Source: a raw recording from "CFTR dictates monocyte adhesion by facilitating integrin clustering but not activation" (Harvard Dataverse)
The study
The authors ask how CFTR, the channel mutated in cystic fibrosis, affects monocyte adhesion and integrins. The flow assays were filmed on three days, with or without the chemokine CCL2 and with 0, 10 or 50 uM CFTR inhibitor.

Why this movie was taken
It is one of many fields recorded to compare these conditions; it was not chosen for what it shows and may be uneventful. Here CCL2 is present, with 50 uM CFTR inhibitor (compound and timing not recorded). The paper describes a chamber coated with P-selectin and ICAM-1. Monocyte source, shear stress and time since flow began are unknown. Greyscale is transmitted light with DIC-like relief; nothing is labelled, so integrins cannot be seen. Dark bands at top and bottom appear to be channel walls. Flow runs right to left (inferred). 512 x 512 px, about 0.97 um per pixel (inferred); 30 raw frames, 0.1 s apart (rate inferred), 0 to 2.9 s, without registration or shading correction. 'Adherence' names the assay, not each cell's behaviour. Cell density differs between fields, and so short a clip cannot show long-term attachment.

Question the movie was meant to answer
Under flow, with CCL2 and 50 uM CFTR inhibitor, which monocytes stay in place, which move, and how?

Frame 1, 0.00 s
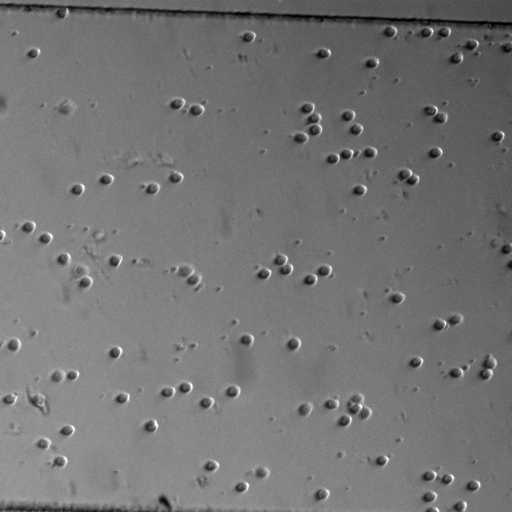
These monocytes lie in a flow chamber coated with P-selectin and ICAM-1, which stands in for inflamed vessel wall. In work on other leukocytes, PSGL-1 on microvilli forms brief bonds with P-selectin; drag breaks them at the rear while new ones form in front, so the cell rolls. CCL2, acting through CCR2, then makes the β2 integrins LFA-1 and Mac-1 hold ICAM-1 better, both by raising their affinity and by clustering them, which arrests the cell before it spreads and crawls. Monocytes lacking CFTR are reported to activate β2 integrins normally but to cluster them poorly, and so to adhere less (PMC13685610). The inhibitor is here at 50 uM, and integrin state can only be inferred from motion.

At this moment roughly 90 cells occupy the chamber, nearly all compact and round, about 12 um across, so few have flattened on ICAM-1. That fits rolling or recently arrested cells equally well. Many sit in pairs or short groups, perhaps because a bound cell slows or captures followers, though clumping before entry is possible. One elongated, irregular cell near the lower left may be spread or damaged. Several paler cells probably lie at a different height or are less intact. A still cannot separate firm from rolling adhesion; displacement over the next frames will.

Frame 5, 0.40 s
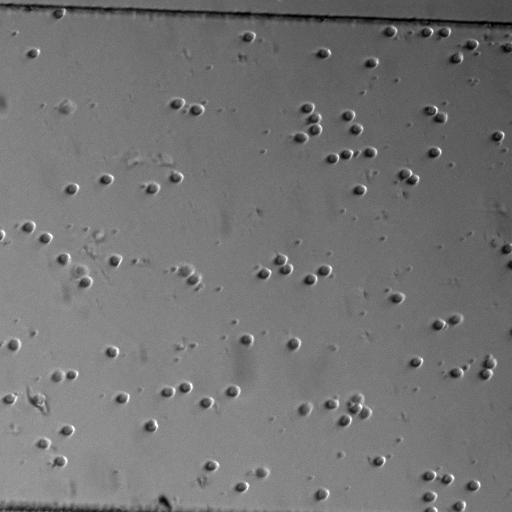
Most of these monocytes are holding firmly against the flow: the great majority shift less than 0.1 µm in 0.4 s, too little for even very slow continuous rolling. Arrest, probably through integrins on ICAM-1, is plausible, although a pause on P-selectin would look the same over so short a time. Blocking CFTR has evidently not left the whole population mobile.

A minority move downstream independently of still neighbours. The fastest, the leading cell of a loose row of four, travels roughly 5–6 µm, or about 14 µm/s on average, most of it in a burst above 20 µm/s near 0.2–0.3 s; three others, including one beside the channel wall, cover about 3 µm (7–8 µm/s). They stay round and advance in uneven steps. That pace suits selectin rolling, with bonds breaking behind and forming ahead, though rotation is not resolved. Several more, including the downstream member of one close pair, creep about 1 µm or less, clearly more than the held cells around them. Another cell's edge appears upstream, so delivery continues.

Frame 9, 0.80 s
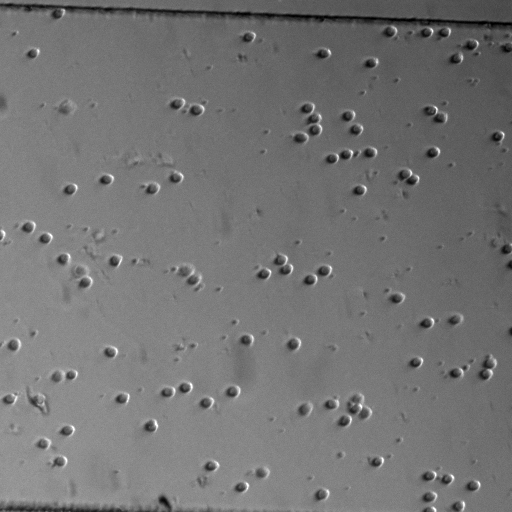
One monocyte loses its hold and is recaptured within a fraction of a second. This is the downstream member of the close pair, seen creeping earlier. It moves about 2 µm up to 0.50 s, is smeared between two positions at 0.60 s, then is already slowing at its new site by 0.70 s, almost 12 µm downstream of its start by 0.80 s. About 9 µm of that is one jump, leaving its still neighbour behind. The last load-bearing bonds probably broke under drag, after which fresh P-selectin bonds caught the cell before it was swept away; in neutrophils on P-selectin, breaking a single membrane tether makes the cell jump forward in this way (PMC4928115). Separation from its neighbour may also have contributed. Quick re-arrest through activated integrins is possible, but its drift of about 1 µm afterwards shows that it is not firmly held.

The earlier fastest cell now covers less than 2 µm. The cell at the wall, which had moved about 3 µm in the previous interval, creeps only about 0.5 µm, while several others creep 1–2 µm. Such changes of pace fit stop-and-go rolling. Most monocytes remain in place, so with CFTR inhibitor present, stationary and transiently mobile cells coexist.

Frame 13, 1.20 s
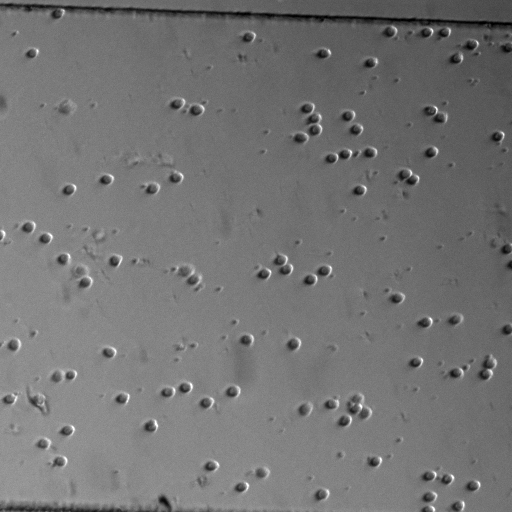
The adherent population stays divided between held and slowly travelling monocytes, and no cell repeats the sudden release and recapture seen before. Most, including the touching groups, show no resolvable displacement in another 0.4 s. Some load-bearing contacts therefore outlast the whole 1.2 s so far. That is what ICAM-1 arrest would look like, but durable P-selectin tethers could do the same.

A minority keep moving with the flow, separately from still neighbours. Several round cells advance about 2 µm, or roughly 5 µm/s, and others about 1 µm. These small gains suit slow rolling, with only a few bonds turning over at a time. The fastest visible cell is arriving from upstream, its leading edge advancing perhaps 5–6 µm. It is probably already tethered, since free cells in shear flow usually travel much faster.

No moving cell visibly flattens or clearly converts to lasting arrest. Without matched control fields, this mixture cannot be attributed to CFTR inhibition.

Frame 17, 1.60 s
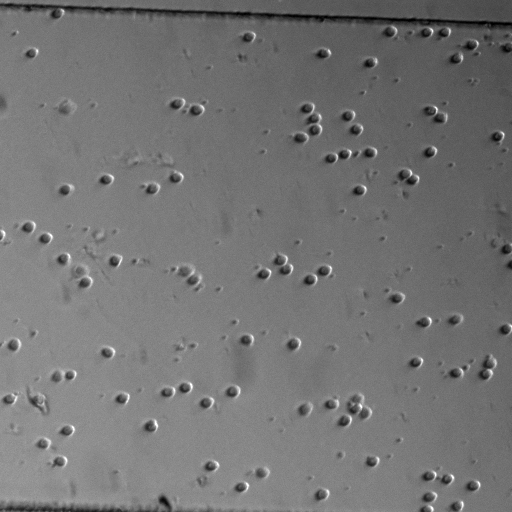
The monocytes still on the move are rolling at uneven rates, and one has sped up again after a slow spell. The leading cell of the loose row of four, the early fast roller that later slowed to 2 µm or less per interval, advances about 3.5 µm, most of it in one step of about 2.4 µm between 1.50 and 1.60 s, while its three followers hold. Such unevenness at steady drag suits a few P-selectin bonds breaking and reforming at random. During its slow spell it never stopped creeping, so it was still rolling, not arrested.

Another cell, toward the lower wall on the upstream side, creeps more evenly, about 2 µm in total, as expected if small numbers of bonds turn over continuously. The cell that has just arrived at the upstream edge also gains about 2.5 µm, and a handful more gain 1–1.5 µm. No cell detaches.

Most monocytes, including the tight clusters and the paler cells, stay put and keep their outlines. Over 1.6 s they have shifted no more than about 0.1 µm, whereas even the slow rollers keep creeping. That sharp division makes integrin–ICAM-1 arrest despite the inhibitor somewhat more plausible, though not proven.

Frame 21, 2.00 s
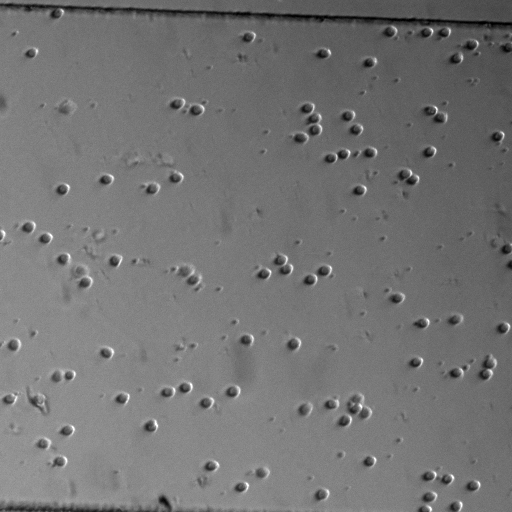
Rolling continues in the same small minority of monocytes, and its pace still differs from cell to cell, and from moment to moment, under what should be similar drag. The leader of the loose row of four gains about 3 µm, nearly half of it in the first 0.1 s, so it has still not arrested. The cell near the lower wall on the upstream side also covers about 3 µm, starting near 10 µm/s and slowing to about 3 µm/s. Both patterns are what a few P-selectin bonds would give, each one that breaks or forms changing the load on the rest.

Two cells on the upstream side each advance roughly 2–3 µm and also drift sideways by about 1 µm, in opposite directions. That argues against a tilt of the stream and suggests uneven bonding across the contact.

A handful of others creep 1–1.5 µm. The clusters and most single cells hold, now for 2 s, and none detaches or visibly spreads. No roller has yet come to a complete stop, so transition from rolling to arrest remains unseen.

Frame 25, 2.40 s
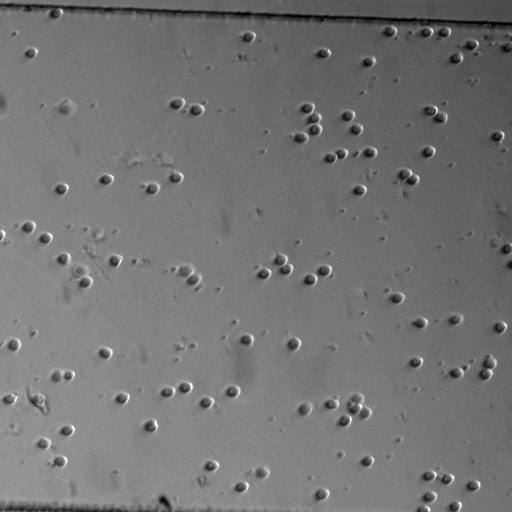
The rolling minority keeps turning over its bonds, and one monocyte has just rolled into a slower one. This cell, just upstream of a neighbour near the central upper cluster, advances about 2 µm in small steps until their edges meet. The neighbour is not arrested: it creeps about 0.3 µm here and has moved about 3 µm since the start, more slowly than its follower. A second roller, in the lower downstream part of the field, comes up against a pale cell that is truly still. Touching pairs can therefore assemble on the surface, where a slow or stationary cell blocks the path or offers secondary tethering. Whether contact will stop either roller is not yet clear.

The quickest cell, near the upstream edge, gains about 3 µm, faster in the second half (about 5, then 10 µm/s), with a slight sideways drift. The monocyte that slipped at 0.60 s creeps about 2 µm. A small bump on its leading side has travelled with it since soon after that slip, so it belongs to the cell and is not a fixed particle, perhaps a fold or a piece of attached material.

Most others, including the clusters, hold through 2.4 s without visible spreading, and none detaches.

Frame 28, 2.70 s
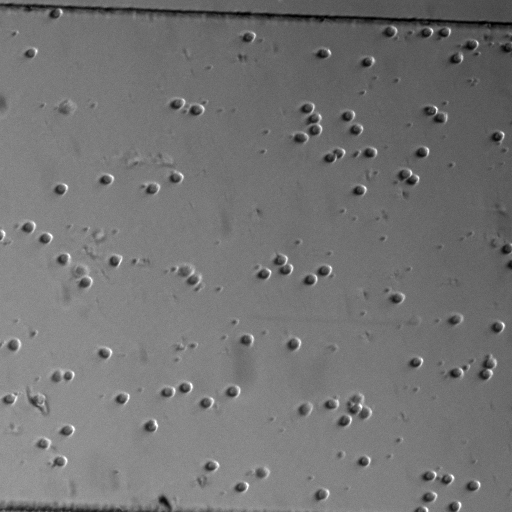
One rolling monocyte has just lost all its bonds and been carried away, the first complete detachment seen here. It is the cell that slipped and was recaught near 0.60 s. It crept about 3 µm between 2.40 and 2.60 s, faster than before, and the bump on its leading side shrank as it advanced, as if rotating under the cell. By 2.70 s it has gone, leaving a faint ghost at its old site and a streak some 160 µm long pointing downstream, nearly parallel to the wall. That implies well over 1 mm/s, over a hundred times rolling speed, and directly supports the inferred flow direction. Its last P-selectin tethers probably failed without replacement; any activated integrin was evidently not load-bearing.

By contrast, a cell upstream of the central upper cluster hops about 4 µm between 2.50 and 2.60 s, then is slowed back to rolling at about 5–6 µm/s, so it was recaught without being arrested. The roller that met its slower neighbour gains nearly 3 µm more and now overlaps it, edging slightly sideways, so contact did not stop it; the neighbour barely moves. Most others hold. One loss cannot be attributed to CFTR inhibition.

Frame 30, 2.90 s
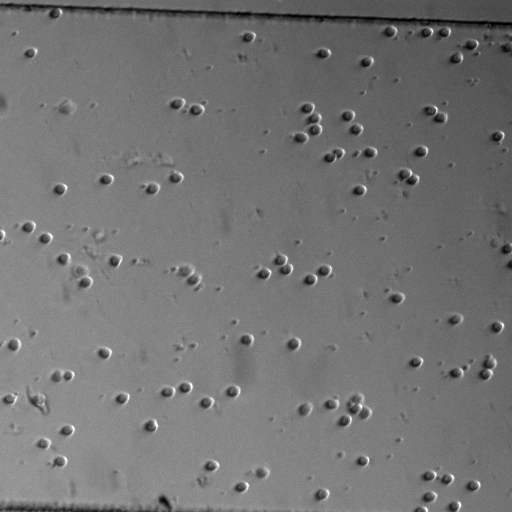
The detached monocyte is carried away by the stream without being recaptured in view. At 2.80 s a fainter streak, roughly 230 µm long, begins where the earlier one ended and runs downstream; by 2.90 s no cell remains along that path. This suggests around 2 mm/s or slightly more, probably too fast or too far from the surface for P-selectin to re-tether it, unlike the earlier short slip. No particle remains at the site it left, so the bump that had shrunk at its leading side was carried off with the cell, which supports its having turned underneath as the cell rolled.

The adherent cells change little. Several, including one upstream of the central upper cluster and one toward the lower wall, roll on by about 1 µm, clear of the held cells, which do not move. The roller overlapping its neighbour advances only about 0.4 µm, much slower than just before, but 0.2 s cannot distinguish the start of arrest from a slow spell.

Over 2.9 s, most monocytes stay in place despite CFTR inhibition, a minority roll unevenly, and one is lost. The held cells are compatible with integrin–ICAM-1 arrest, but none visibly spreads, and persistent selectin tethering remains possible. One field cannot by itself show any effect of the inhibitor.

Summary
Monocytes on this P-selectin and ICAM-1 coating balance drag against adhesive bonds. In other leukocyte work, brief selectin bonds support rolling, and chemokine-activated integrins bind ICAM-1 to arrest the cell.

Here, about 77 of roughly 90 cells, including most clusters, hold from 0.00 to 2.90 s, shifting no more than about 0.2 µm and without visible spreading. Fourteen round cells travel roughly 3–22 µm downstream, unevenly and independently of still neighbours, as rolling would produce, so still and moving cells are sharply divided. One near the lower wall averages about 6 µm/s but varies between about 3 and 13 µm/s. The leader of the loose row of four covers about 17 µm in bursts and slows overall. One of the fourteen enters from upstream, its edge visible within 0.3 s, lurches about 6 µm at 0.80–1.00 s and rolls on.

The downstream member of a close pair slips about 9 µm around 0.60 s, is recaptured and creeps on. This same cell is lost by 2.70 s, its streaks implying about 2 mm/s. Meanwhile, one roller meets and then overlaps a slower neighbour (2.40–2.90 s).

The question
Partly answered. Most monocytes stay in place, as comparing 0.00 with 2.90 s shows. Roughly 15% move, mostly by slow, uneven creeping consistent with rolling (0.80, 1.60 and 2.40 s). Short hops also occur, at about 0.60 s and 2.50–2.60 s, and one cell detaches completely at 2.70–2.80 s.

So, 50 µM inhibitor does not abolish stationary adhesion here. Over 2.1 s, about half the cells moved more than 1 µm in two same-day fields without CCL2, against about 7% in one with CCL2 alone, 6% in one with 10 µM inhibitor, and 13% and 17% in this and another 50 µM field. That suggests more holding with CCL2 and perhaps a partial loss at 50 µM, but the fields are few, their density differs and shear is unknown. Some cells hold without CCL2, so stillness alone does not prove CCL2-driven arrest. Integrins are unlabelled, rotation is suggested in only one cell, and 2.9 s is too short to establish lasting arrest.

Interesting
1. The monocyte that slipped at 0.60 s is the one lost at 2.70 s. A slip may mark a cell with few tethers or with poorly activated or poorly clustered integrins; CFTR-deficient monocytes are reported to fail at clustering, not activation (PMC13685610). I am confident of its identity, but one case cannot establish a link. Test: track many cells, compare detachment after slips with that of matched rollers, and image integrin activation and clustering.

2. Two rollers slow progressively: the row leader, and a cell level with the held singles in the lower half, which gains about 4.5, 3, 2, then 1 µm over successive 0.8 s periods, the last being 0.5 s. Bonds may be accumulating, perhaps through integrins, but several other rollers speed up late, so chance or patchy coating is as likely. Confidence is low. Test: film longer, with and without CCL2 or LFA-1/Mac-1 blockade, on mapped coatings.

3. A roller reaches a neighbour that creeps only about 3 µm in total, yet contact does not stop it at once: it shifts slightly sideways and overlaps the neighbour before slowing at 2.70–2.90 s. It may be climbing over or squeezing past. A second roller comes up against a still, pale cell and slows to about half its pace. The overlap is clear, but its depth is not, and two contacts cannot show that touching slows a cell. Test: use fast three-dimensional imaging and block PSGL-1 or L-selectin.

